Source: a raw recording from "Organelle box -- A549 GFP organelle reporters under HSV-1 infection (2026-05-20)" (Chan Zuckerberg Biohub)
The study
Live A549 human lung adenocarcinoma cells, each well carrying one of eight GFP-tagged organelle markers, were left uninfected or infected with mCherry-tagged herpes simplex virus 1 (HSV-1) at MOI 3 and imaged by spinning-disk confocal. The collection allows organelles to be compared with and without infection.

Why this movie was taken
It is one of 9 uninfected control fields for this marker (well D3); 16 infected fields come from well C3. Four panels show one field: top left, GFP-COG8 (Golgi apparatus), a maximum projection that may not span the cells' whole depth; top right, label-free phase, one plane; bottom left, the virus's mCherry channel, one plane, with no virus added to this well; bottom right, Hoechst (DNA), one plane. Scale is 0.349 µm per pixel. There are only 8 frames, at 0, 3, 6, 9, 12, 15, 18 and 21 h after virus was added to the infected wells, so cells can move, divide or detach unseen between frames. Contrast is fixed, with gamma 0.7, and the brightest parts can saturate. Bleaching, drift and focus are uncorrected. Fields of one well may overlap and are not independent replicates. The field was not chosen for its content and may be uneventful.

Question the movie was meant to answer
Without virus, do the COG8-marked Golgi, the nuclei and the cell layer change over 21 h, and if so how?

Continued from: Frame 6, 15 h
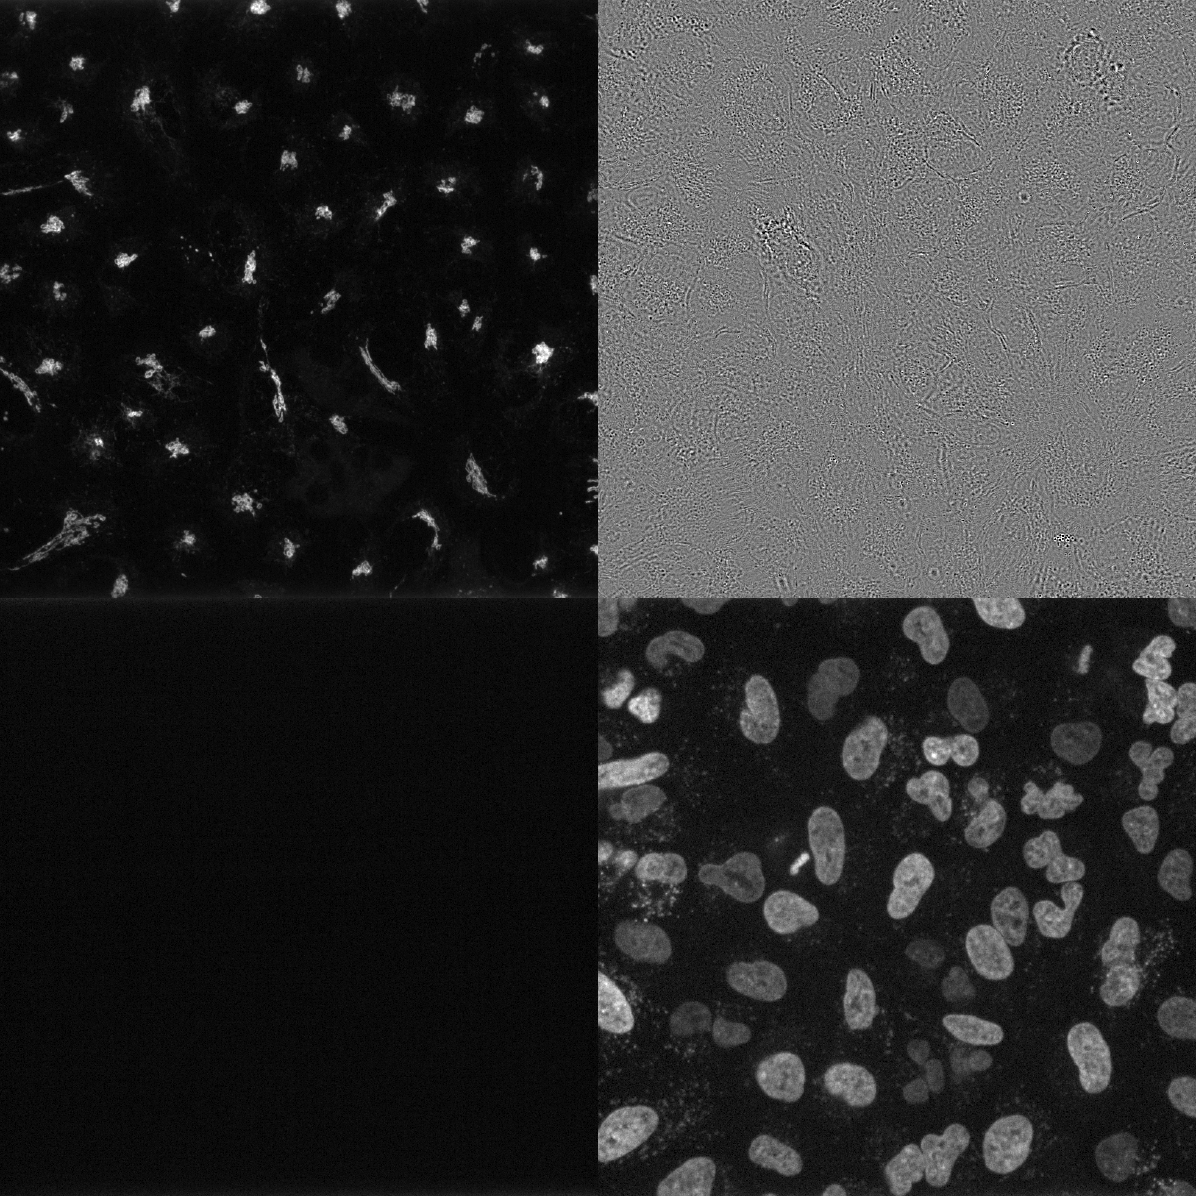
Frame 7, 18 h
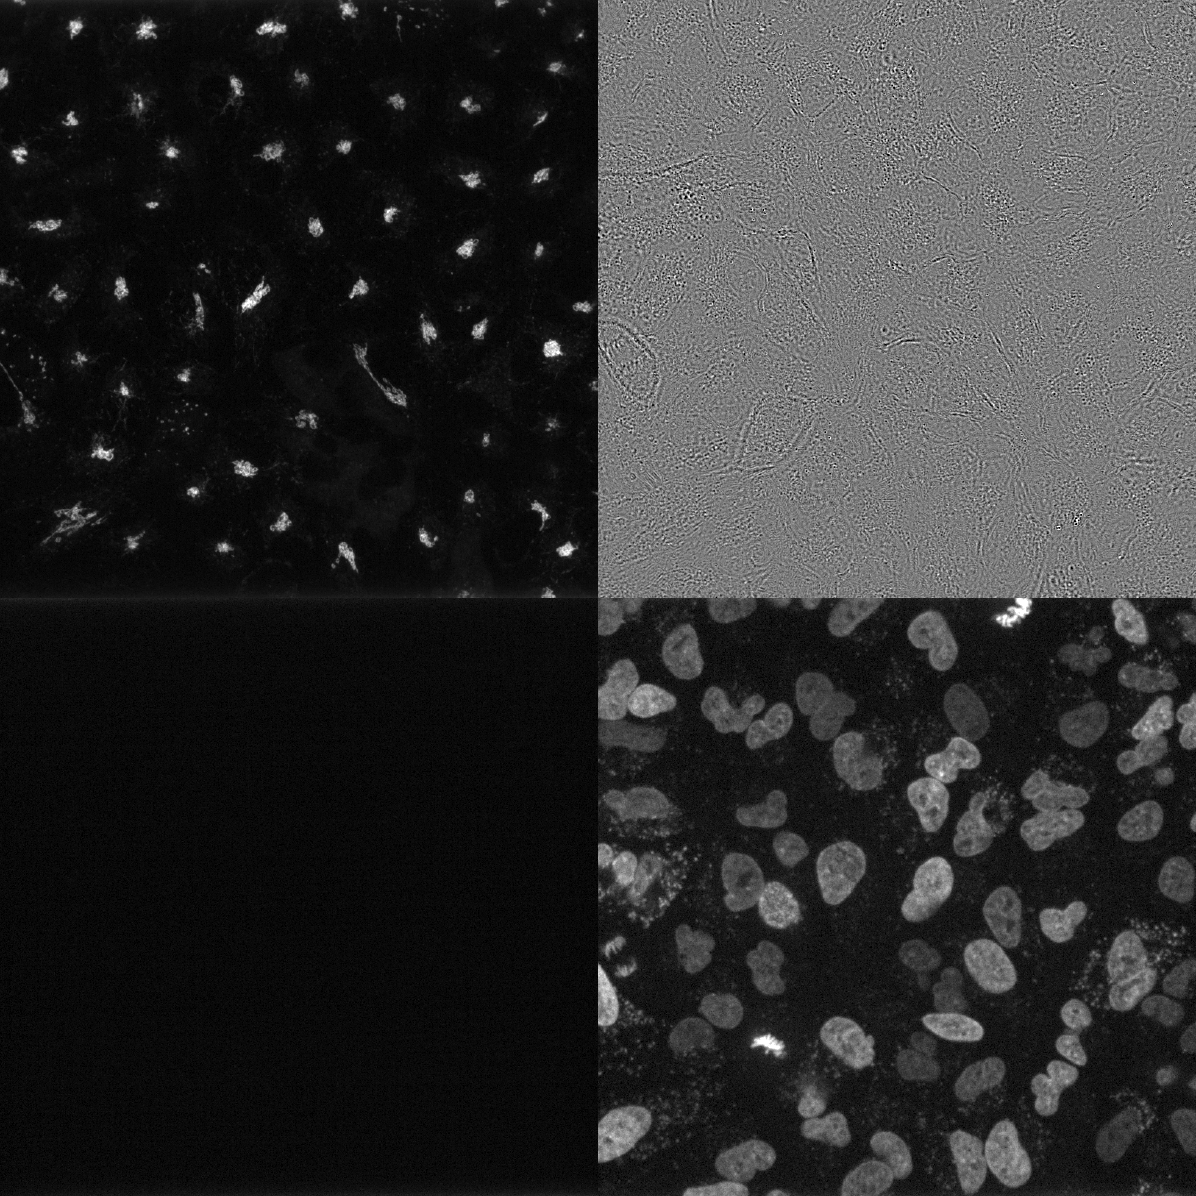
The closed layer is still proliferating, and both plates seen at 15 h have gone. The one left of centre is replaced by two small nuclei with small COG8 bodies, probably daughters reassembling their Golgi. Around the other site lie two dim, lobed nuclei with Hoechst dots like the parent's, each holding less Hoechst signal than the parent nucleus did at 12 h. They are probably its daughters, about 20 µm apart; one has a compact Golgi and the other only a faint COG8 trace.

New cells have entered mitosis. One left of and below centre and one at the top edge have brightly condensed chromosomes and scattered COG8 puncta where interphase Golgi would be compact. The lower cell has a rounded outline in phase. A rounded cell at the left edge also has scattered puncta and two parallel condensed DNA bars, probably anaphase.

Other divisions probably fell between frames: a lacy-Golgi nucleus at left and an elongated one at upper left each gave way to two lobed nuclei with compact Golgi. A similar change at lower right left a chain of small lobes, perhaps uneven nuclear reassembly.

The long central ribbon is no longer evident, and the nucleus most likely to be its owner now has a compact Golgi, so it probably regathered. Another just right of it stays extended. mCherry remains dark.

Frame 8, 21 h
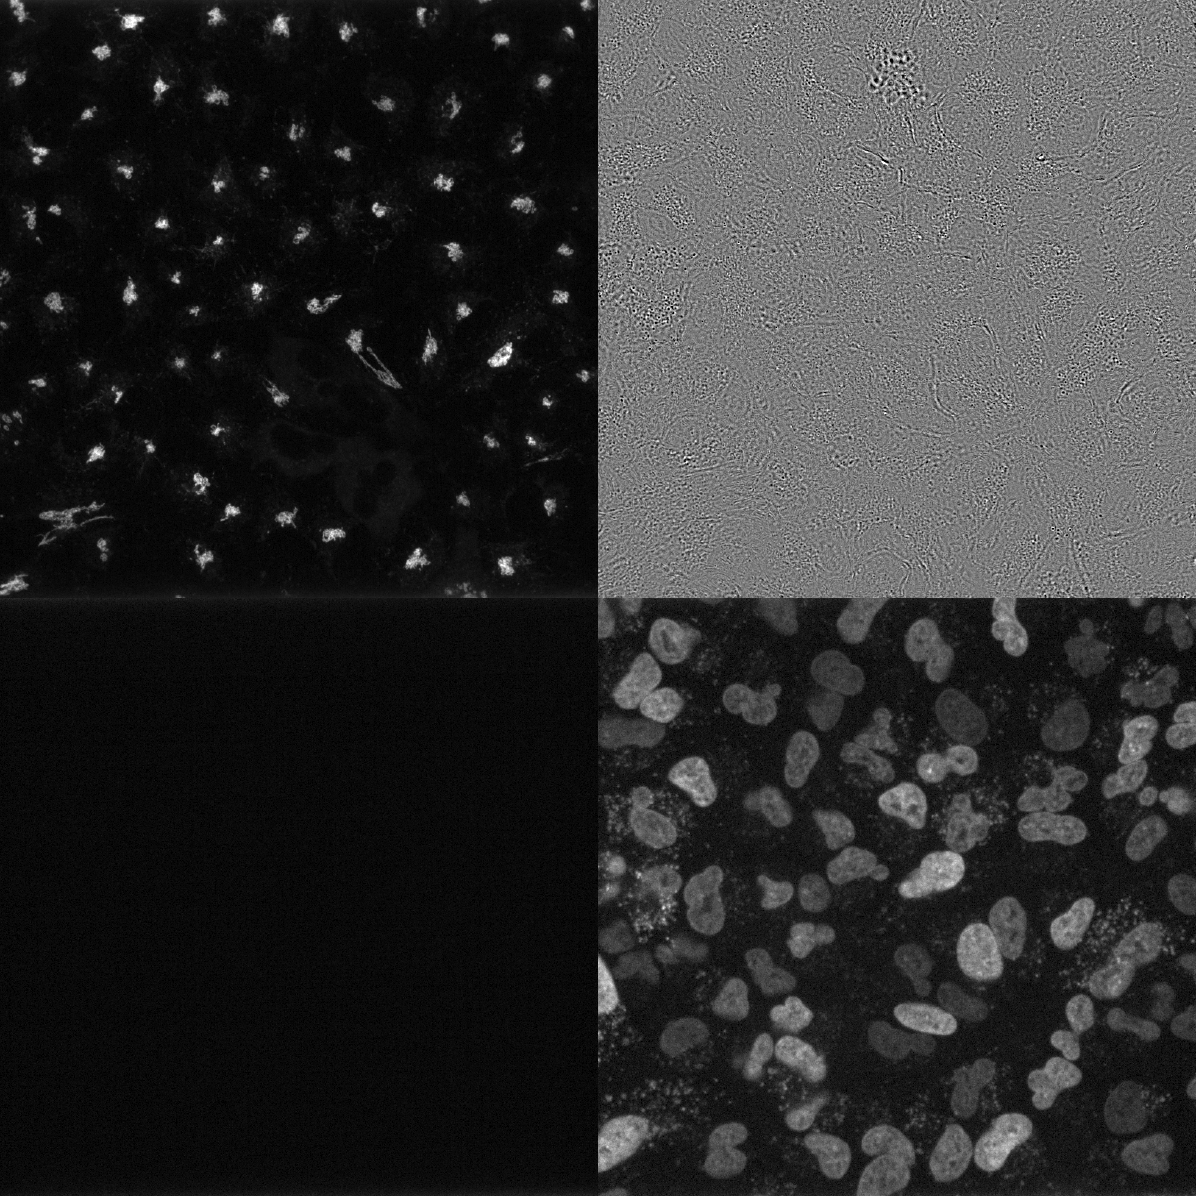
The cells seen in mitosis at 18 h have left it, and no condensed chromosomes remain in view. Left of and below centre, the bright plate is replaced by two small nuclei, each with a small COG8 body nearby, so division and Golgi regrouping fitted within 3 h. The top-edge figure has become a bright lobed mass, either one daughter or two touching, and its COG8 puncta have regrouped beside it. The rounded left-edge cell has flattened, probably into the dim nuclei now there.

Other divisions are inferred. In the crowd left of centre, a coarse-textured nucleus with an open, elongated Golgi and the large nucleus beside it were replaced by several smaller nuclei with small COG8 bodies. At least one of them probably divided, but crowding blurs which nuclei are sisters. Above them, a dot-bearing nucleus with one Golgi gave way to two dim, lobed nuclei with two COG8 bodies.

The extended ribbon right of centre has thinned into paired strands without division. The hazy cells still lack a marked Golgi. mCherry stays dark, so over 21 h the layer closed and crowded, while most Golgi stayed compact and opened mainly around division.

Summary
Cells in this uninfected A549 layer spread, divide and pass on a Golgi that microtubules probably keep gathered beside the nucleus. Between 0 and 6 h, the cells crawled into the openings and closed the layer: open area fell from about 2,600 µm² to 350 µm² at 3 h and none at 6 h. Proliferation then dominated: nuclei in the field rose from about 40 at 0 h to over 70 at 21 h, although movement across the borders adds uncertainty.

The COG8-marked Golgi followed the cell cycle. In a cell above the centre, it opened into a net at 9 h, and by 12 h two small bodies flanked paired nuclei. A cell near the bottom repeated this between 12 and 15 h. At 15 and 18 h, cells with condensed chromosomes had scattered COG8 puncta, consistent with mitotic breakdown. By 21 h, the mitotic cell left of and below centre had been replaced by two small nuclei with compact Golgi bodies. Most interphase Golgi stayed compact, while a few ribbons stretched, regathered or shifted around their nuclei.

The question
Yes, all three change without virus, and the movie answers partly. The layer closes by 6 h (0, 3 and 6 h) and then becomes crowded with more, often smaller nuclei. Most COG8-marked Golgi remain compact and juxtanuclear, roughly doubling in number and becoming smaller, though fading GFP adds to the apparent shrinkage. Dispersal is local and often temporary, as the frames from 9 to 21 h show, so scattered puncta or an open net alone would not prove viral damage. In one infected field viewed for comparison, most cells had scattered COG8 from 9 h and still did at 21 h. Nuclei here also look lobed more often. The mCherry channel stays dark throughout. Three-hour gaps leave many divisions and cell identities inferred, and one field cannot give the variation between wells or measure how infection differs.

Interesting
1. Lobed nuclei become common from 12 h, often just after likely divisions; the upper-right metaphase cell of 15 h is followed by two dim, lobed nuclei, probably its daughters. Normal reassembly after mitosis, crowding, or mitotic errors promoted by Hoechst and light are possible. Two other fields of this well show a weaker rise, and touching nuclei inflate the count; the cause is uncertain. Vary dye and light, and film histone and lamin markers every few minutes.

2. Some cells keep long ribbons without dividing: one right of centre and one at lower left stay extended from 9 to 21 h. Large cell size, G2 delay or senescence could explain this; confidence is moderate. Add cell-cycle reporters and a second Golgi marker.

3. The hazy cells show no COG8-marked Golgi, even though each appears to divide: the upper has two separate nuclei by 15 h, and the lower one's clustered lobes resolve into two larger nuclei by 18 h. GFP may be mislocalised, cleaved or merely autofluorescent; confidence in the mechanism is low. Stain for GFP, endogenous COG8 and GM130.

